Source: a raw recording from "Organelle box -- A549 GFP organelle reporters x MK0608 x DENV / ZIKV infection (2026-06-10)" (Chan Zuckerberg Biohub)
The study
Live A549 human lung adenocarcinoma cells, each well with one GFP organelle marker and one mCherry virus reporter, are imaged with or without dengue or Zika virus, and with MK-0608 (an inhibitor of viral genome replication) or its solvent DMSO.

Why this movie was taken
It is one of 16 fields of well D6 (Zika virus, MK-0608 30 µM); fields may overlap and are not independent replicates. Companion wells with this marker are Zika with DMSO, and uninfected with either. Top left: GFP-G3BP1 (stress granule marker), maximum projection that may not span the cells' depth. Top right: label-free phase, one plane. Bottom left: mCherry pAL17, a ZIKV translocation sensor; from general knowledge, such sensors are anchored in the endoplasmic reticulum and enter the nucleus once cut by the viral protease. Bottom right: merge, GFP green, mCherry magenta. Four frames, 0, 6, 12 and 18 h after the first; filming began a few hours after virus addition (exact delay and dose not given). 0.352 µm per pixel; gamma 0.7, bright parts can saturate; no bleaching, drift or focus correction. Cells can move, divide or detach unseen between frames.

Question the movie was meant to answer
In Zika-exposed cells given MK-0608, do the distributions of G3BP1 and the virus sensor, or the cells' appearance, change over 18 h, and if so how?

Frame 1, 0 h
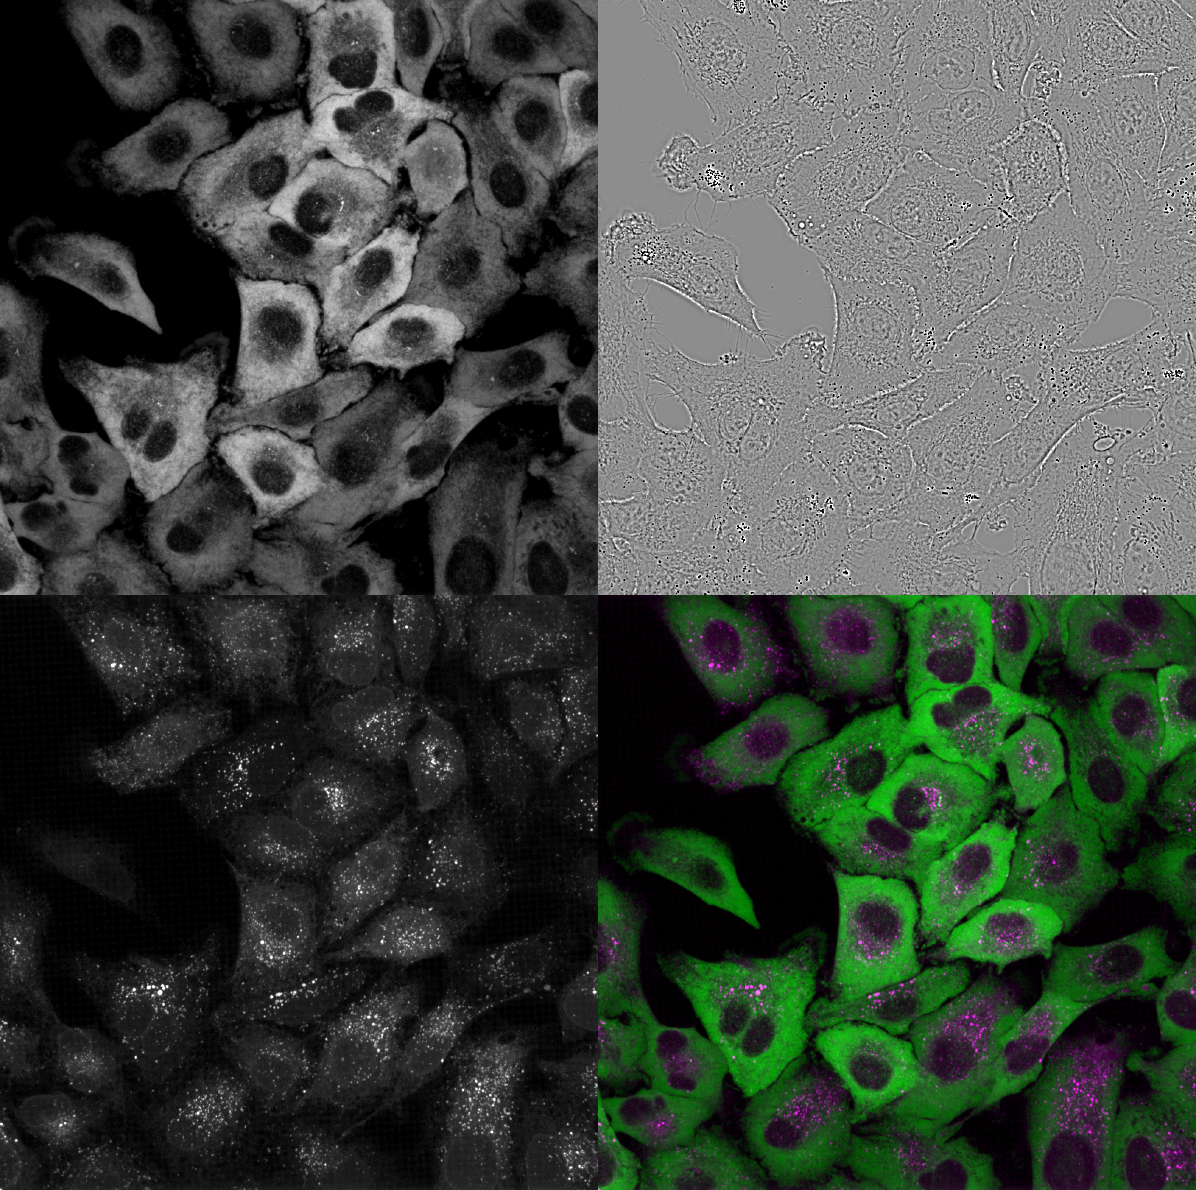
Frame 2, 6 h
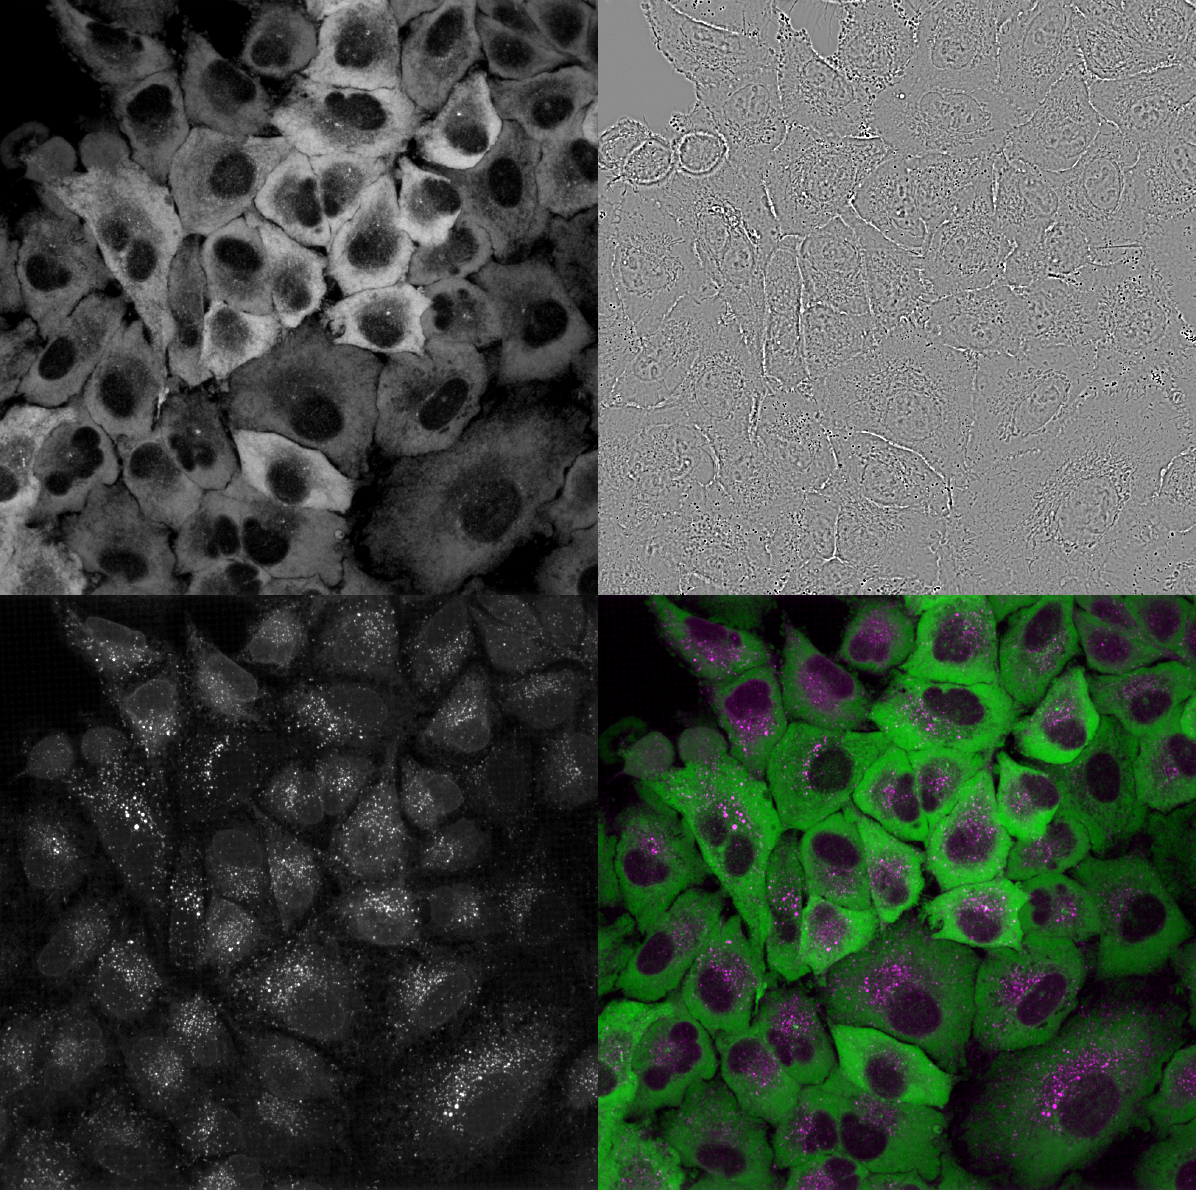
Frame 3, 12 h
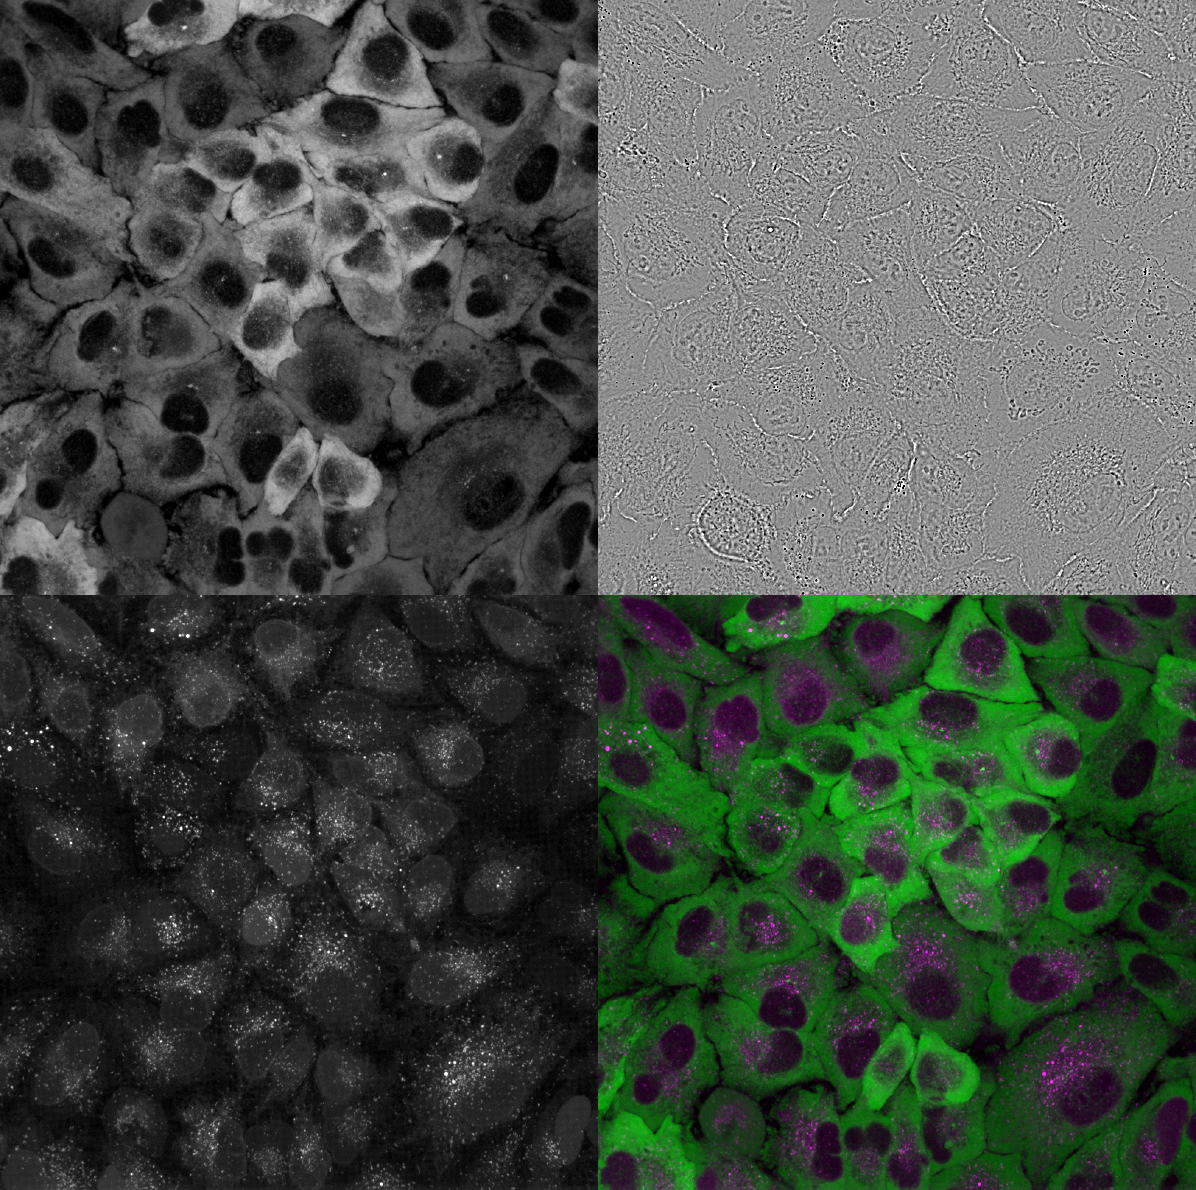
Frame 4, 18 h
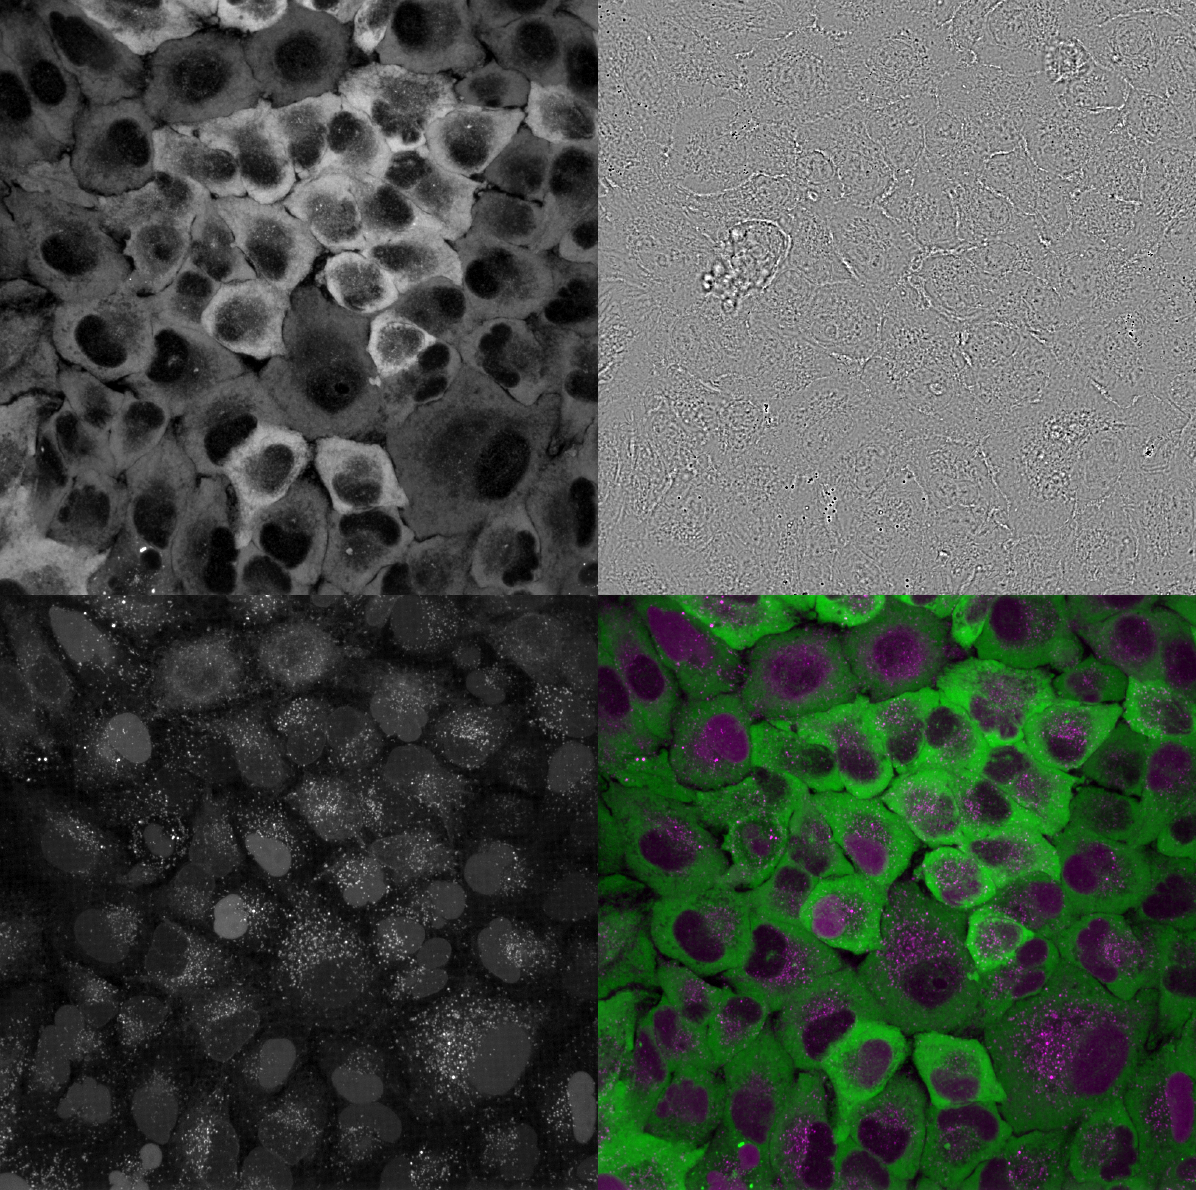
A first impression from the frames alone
Sensor release breaks through MK-0608 late and cell by cell. Nuclei at least twice as bright in sensor as their cytoplasm rise from none at 0 h to about one in ten, one in six and two in five. Uninfected wells stay at a few percent, and Zika-DMSO passes half by 12 h. Filled and dim nuclei sit side by side in one drug dose, so the response differs between cells and is not a uniform partial block. Inference: cells may differ in activation of the nucleoside analogue to its triphosphate, in incoming virus dose, or in time of infection, including second-round infection from cells that escaped. The lag may equally reflect drug running down over time.

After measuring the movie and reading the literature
Antiviral delays Zika sensor release, roughly half a day
In three fields of one well given the antiviral MK-0608, the Zika sensor still moved into nuclei but later than in an undrugged well, and in two of the three the cell-to-cell patchiness was no greater than in the undrugged cells at a matching earlier time.

What could not be tested comes first: there is one well per condition, one DMSO field was opened, frames are 6 h apart, and no viral RNA or NS3 stain exists. Cause and mechanism are therefore inferred.

The observation is real. In Zika-exposed A549 cells given MK-0608 the sensor starts reticular and punctate, and by 18 h it fills many nuclei beside dim ones. With nuclei outlined from GFP alone, 3/27, 4/40, 7/44 and 21/45 reached ratio 2 in this field, and 7/80, 17/117, 42/128 and 92/140 over three fields of the well. Uninfected fields stayed at 7-10%, the floor of the measure. The DMSO field went 4/39, 25/43, 39/41, 30/31. The same processing was applied to every well, and crowded uninfected fields stayed flat, so bleaching, focus or display do not produce the rise. How the sensor projection was made is not stated; overlap of nucleus and cytoplasm in depth, with gamma and resizing, would blur the ratio and can smear two classes into one, so the shape of the distribution is less secure than the rise.

The reader's inference is not secured. Filled and dim nuclei side by side were taken to show that cells respond differently to the drug, not a uniform partial block. The undrugged field at 6 h shows the same mixture. Pooled drugged nuclei at 18 h are not distinguished from it (KS p 0.28) and differ from DMSO at 0, 12 and 18 h. Spread relative to DMSO at 6 h is 1.01 in D6_7 and 0.95 in D6_5. By pooled median, 18 h with drug equals 6.7 h without; by field 3.5 to 7.3 h. A common slowing or delay over ordinary unsynchronised infection is sufficient for two of three fields.

The third speaks against it: D6_13 is wider (1.39, interval 1.06-1.86) and at 12 h fits two components better; its neighbours also resemble each other, as in DMSO. D6_5 differs from DMSO 6 h in KS (p 0.03). The KS test had 0.68 power for an all-or-none mix, and component counting misfires in 6 of 8 uninfected field-times. An extreme split into blocked and fully escaped cells is too wide for the pooled data (SD 1.01-1.22 against 0.78), but milder differences between cells remain possible.

Incomplete block is expected: published EC50s are 1.3-20 uM in Vero. G3BP1 granules begin in two drugged fields at 18 h, without a significant link to filled nuclei.

The nearest opened papers describe the drug in bulk assays (PMC4862633) and a similar reporter in live A549 (PMC5850402); heterogeneity without drug is known (PMC5826272). A possibly closer single-cell antiviral paper could not be opened. What remains is a live estimate of the delay in one well: sound, but largely expected.

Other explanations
(a) Real cell-to-cell difference in drug effect (about 15%). For: D6_13, wider spread and two components at 12 h. Against: D6_7 and D6_5 show no excess spread; the DMSO field at 6 h is as mixed. Test needed: per-cell kinetics or drug triphosphate; not available. (b) Second-round infection (about 10%). For: neighbour correlation in D6_13 (0.29, p 0.04 at 12 h; 0.48, p 0.001 at 18 h). Against: absent in D6_7 (p 0.12) and D6_5 (p 0.31) at 18 h, and equally present in DMSO C6 (0.43, p 0.005 at 6 h). Test needed: neutralising antibody. (c) Well D6 had a lower dose or later infection irrespective of drug (about 7%): 1 well per condition, not excludable. (d) Drug run-down (about 4%): not testable. (e) Protease from incoming genomes without replication (about 3%): against it, G3BP1 granules begin in 2 of 3 D6 fields at 18 h, though the link to filled nuclei is not significant and D6_7 has none. (f) Imaging or segmentation artefact (about 1%): uninfected fields at equal density stay flat. Several can act together.

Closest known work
Nearest opened: PMC4862633 (passages): 7DMA, the same compound as MK-0608, inhibits ZIKV in Vero; EC50 1.3-20 uM by assay, 22 uM cuts RNA yield 1.7 log10, RNA onset 10-12 h after infection. Same drug and virus; bulk or fixed readouts, no single-cell timing. PMC5850402 (passages): protease-cleaved NLS-GFP ZIKV reporter in live A549, fraction of nuclear-GFP cells over time; same sensor principle and cell line; no MK-0608 in the passages read. PMC5826272 (passages): DENV/ZIKV load very heterogeneous and unsynchronised between cells. PMC11598947 (passages): single-cell poliovirus start point and slope, including with a capsid inhibitor; cites Liu 2019, 'More than efficacy revealed by single-cell analysis of antiviral therapeutics', possibly nearer, which I could not open. PMC9640912, PMC5697845 (not opened): DENV protease reporters. Left as new: only the live single-cell timing of sensor release under this drug and its spread against a stage-matched control, in one well.

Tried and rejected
First ring ratio included dark gaps and gave false high values (15% at 0 h in D6_7); replaced by GFP-positive cytoplasm. First script timed out. Ratio against GFP level: not consistent. Against nuclear area: rho 0.26-0.31 in five of six D6 field-times, 0.03 in the sixth. Against total sensor: rho -0.20 to 0.34 in D6, 0.42-0.46 in C6, so sensor amount may contribute to the ratio. Neighbour clustering: one D6 field, and also DMSO. Granules against filled nuclei in D6 at 18 h: 7/8 granule cells filled against 85/132 others, p 0.26. BIC and KS-against-mixture tests proved weak or overstated. Onset versus rate is not separable at 6 h spacing.

